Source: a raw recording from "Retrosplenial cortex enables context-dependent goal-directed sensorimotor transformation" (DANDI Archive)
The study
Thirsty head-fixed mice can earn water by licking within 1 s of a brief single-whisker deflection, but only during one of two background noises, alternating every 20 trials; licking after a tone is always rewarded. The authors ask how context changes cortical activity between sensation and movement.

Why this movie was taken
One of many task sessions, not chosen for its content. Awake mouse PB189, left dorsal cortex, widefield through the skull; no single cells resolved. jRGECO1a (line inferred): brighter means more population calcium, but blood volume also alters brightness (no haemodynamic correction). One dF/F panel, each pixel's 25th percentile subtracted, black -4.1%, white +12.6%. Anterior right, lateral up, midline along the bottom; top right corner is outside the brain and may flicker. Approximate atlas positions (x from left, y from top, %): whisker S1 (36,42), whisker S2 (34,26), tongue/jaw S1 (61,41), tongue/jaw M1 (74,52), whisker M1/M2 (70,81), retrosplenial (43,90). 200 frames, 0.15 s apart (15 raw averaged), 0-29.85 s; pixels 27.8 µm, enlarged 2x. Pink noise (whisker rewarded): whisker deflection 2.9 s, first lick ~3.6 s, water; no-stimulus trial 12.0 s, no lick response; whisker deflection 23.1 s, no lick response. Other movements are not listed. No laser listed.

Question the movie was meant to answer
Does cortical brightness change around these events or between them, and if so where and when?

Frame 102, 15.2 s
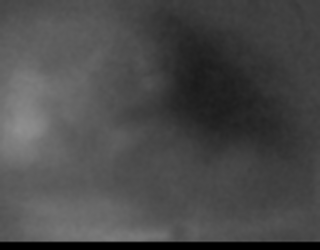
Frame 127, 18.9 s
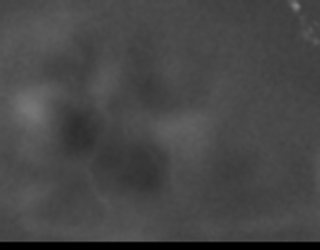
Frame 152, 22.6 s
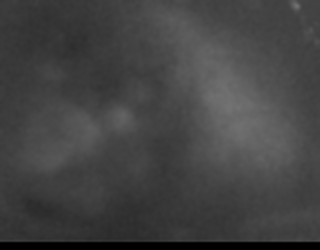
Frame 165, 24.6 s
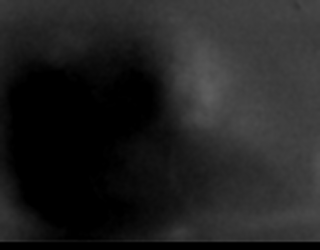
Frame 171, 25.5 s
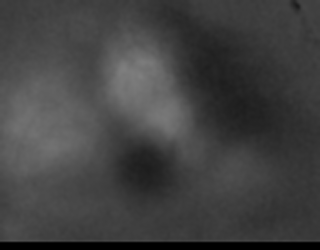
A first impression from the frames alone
Push-pull between face and limb maps: face S1 bursts coincide with a compact limb S1 trough, and limb activity with a dim face area. Seen: at 15.3, 18.8 and 25.5 s face S1 is bright while a sharply placed dark patch occupies limb S1. The converse appears at 7.7 s (bright limb focus beside a dark face patch) and at about 15.8-16.2 s (limb S1 bright, anterior/face cortex dim). The dark limb patch resembles the round hindlimb/trunk focus seen bright at 4.3 and 8.1 s. A common blood or lighting change would move both areas the same way. Inference: competitive or lateral inhibition, a shared thalamic switch, or behavioural alternation between body and face movement. The licking epoch, when both rise, shows that the antagonism is conditional on state.

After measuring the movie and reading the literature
Face and limb cortex: no seesaw found
In a few snapshots the face part of a mouse's touch cortex lights up while a nearby patch, probably hindlimb or trunk, is dark, but over five recordings the two brighten and dim together or independently rather than in opposition.

The first reader saw a seesaw between face touch cortex and a limb patch. The decisive tests of cause, movement traces and silencing, cannot be run here, so what follows concerns only whether a seesaw exists in five calcium clips from three mice.

The striking pictures exist, but only one of three is a clean opposite step. At 15.3 s the face patch jumps from 0.7 to 3.6% while the limb patch falls from +1.0 to -1.4%. At 18.75 s the limb was already sinking and stayed low after the burst. At 25.5 s it was already low and rose slightly. In the converse cases, both patches rise around 8 s, and near 16 s the face dims as part of a broad anterior dip.

Taken whole, the patches do not oppose each other. Correlation is positive, raw and fast, in 5 of 5 calcium clips (0.75 and 0.27 here). At 22 face bursts the limb is above its running level in 14 and steps down in only 5, as often as it steps up. Opposite-sign frames are fewer than shifting one trace in time produces (7 versus 11.1).

Some measurements point the other way. Opposite-sign frames exceed those of other patch pairs equally far apart in the main clip and PB177. After subtracting local surroundings the correlation is negative in PB175 and PB177 (about -0.37). PB175 also has a partial correlation of -0.52. Weak local opposition is therefore not excluded; none of it shows the limb falling on average at face bursts.

I first thought the limb patch was reliably spared from face bursts. A stricter test, against sites at the same distance from the face patch, supports this in 2 of 5 clips (main, rank 0.06; PB175, rank 0.02), not in PB177 or the same mouse's other two clips. It is a lead, not a rule.

The simplest account is a shared brain-wide rise and fall plus partly separate local events. Whether those events follow body movement, or are quiet-state fluctuations, is untested. Blood signal contributes near 16 s, where vessels are visible; the tdTomato clip shows no comparable map. Averaging 15 raw frames could merge two successive events into one apparently simultaneous frame, but doubling the averaging leaves the overall sign unchanged.

The source paper's seeds include no limb area, and the passages read describe no such opposition. The nearest paper opened, PMC7026117, already reports separate spontaneous hindlimb, forelimb and whisker motifs. Partial independence is a new case of that kind; competitive inhibition is not supported.

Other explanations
1. Lateral inhibition or thalamic push-pull (about 8%). For: 15.3 s; the ring-subtracted and same-distance results listed above; PB175 high-pass r reaches -0.25 at one lag (0.45 s). Against: limb rises on average at face bursts in 5 of 5 clips; in the main clip 5 steps down and 5 up; all main lags from -0.6 to +0.6 s positive (0.02-0.27); partial r ordinary for that distance in main. PB175's partial r is -0.52 (rank 0.07), the strongest hint for this rival.
2. Alternating body and face movements (about 15% as main cause, and compatible with independence). For: limb patch rises strongly around licking in several clips. Untested: no movement trace.
3. Blood volume or vessels (about 3% as sole cause). For: dark vessel outlines in frames 106-109. Against: the 15.3 s step within 0.15 s is patch-shaped; the tdTomato clip shows no such map. That control is another mouse and one clip.
4. Projection, averaging or excerpting (about 4%). Each frame averages 15 raw frames (0.15 s), so order within 0.15 s is lost and two successive events could merge into one "simultaneous" frame; this could affect the 15.3 s snapshot. It does not set the overall sign: doubling the averaging gives high-pass r 0.29 against 0.27. The per-pixel 25th percentile makes "dark" relative to this clip but cannot create steps or alter r. A 30 s excerpt chosen near task events limits generality.
5. Global-signal removal: can produce the negative partial r; main and rec_16214111 are ordinary for their distance (ranks 0.21, 0.18), PB175 less so (0.07).

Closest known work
Nearest: PMC7026117 (McGirr 2020; opened, passages): spontaneous forelimb, hindlimb and whisker motifs in mouse voltage imaging, under anaesthesia and in quiet wakefulness. Same: separate body-part patches arise spontaneously. Differs: voltage dye and template matching; opposition between motifs not seen in the passages read. What is left as new: only that in 2 of 5 calcium clips the limb patch joins fast face bursts less than its neighbours do.
PMC10015011 (opened, passages): more local and fewer hemisphere-wide voltage patterns on waking. Differs: not tied to body maps.
PMC6814845 (opened, passages): hindlimb and forelimb seed maps of spontaneous activity, voltage dye, after nerve ligation. Differs: light anaesthesia, injury.
PMC3389675 (opened, passages): review of surround suppression in visual and barrel cortex, the proposed kind of mechanism. Differs: stimulus-driven, within a map.
PMC5444901 (not opened; abstract): interneurons gate up/down states in anaesthetised and non-anaesthetised mice.

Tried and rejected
- Global-signal partial correlation against same-distance pairs: main -0.18 rank 0.21, rec_16214111 -0.22 rank 0.18, PB175 -0.52 rank 0.07, PB177 +0.04, laser 0.00.
- Burst-triggered limb average against shifted traces and random frames: not below chance in any clip.
- Opposite-sign count: below shifted traces in all, above same-distance pairs in main and PB177.
- Lags at 0.15 s: no consistent negative lag; small negative values at some lags in PB175 and others.
- Global-brightness split as stand-in for state.
- ROI/filter variation; seed-fixed distance null, which weakened my own sparing claim from rank 0.02 to 0.06 in main, 0.17 to 0.51 in rec_16214111 and 0.04 to 0.19 in PB177.
Movement epochs and raw-rate lags not testable. Ranks and p values come from short autocorrelated clips, uncorrected for many comparisons.

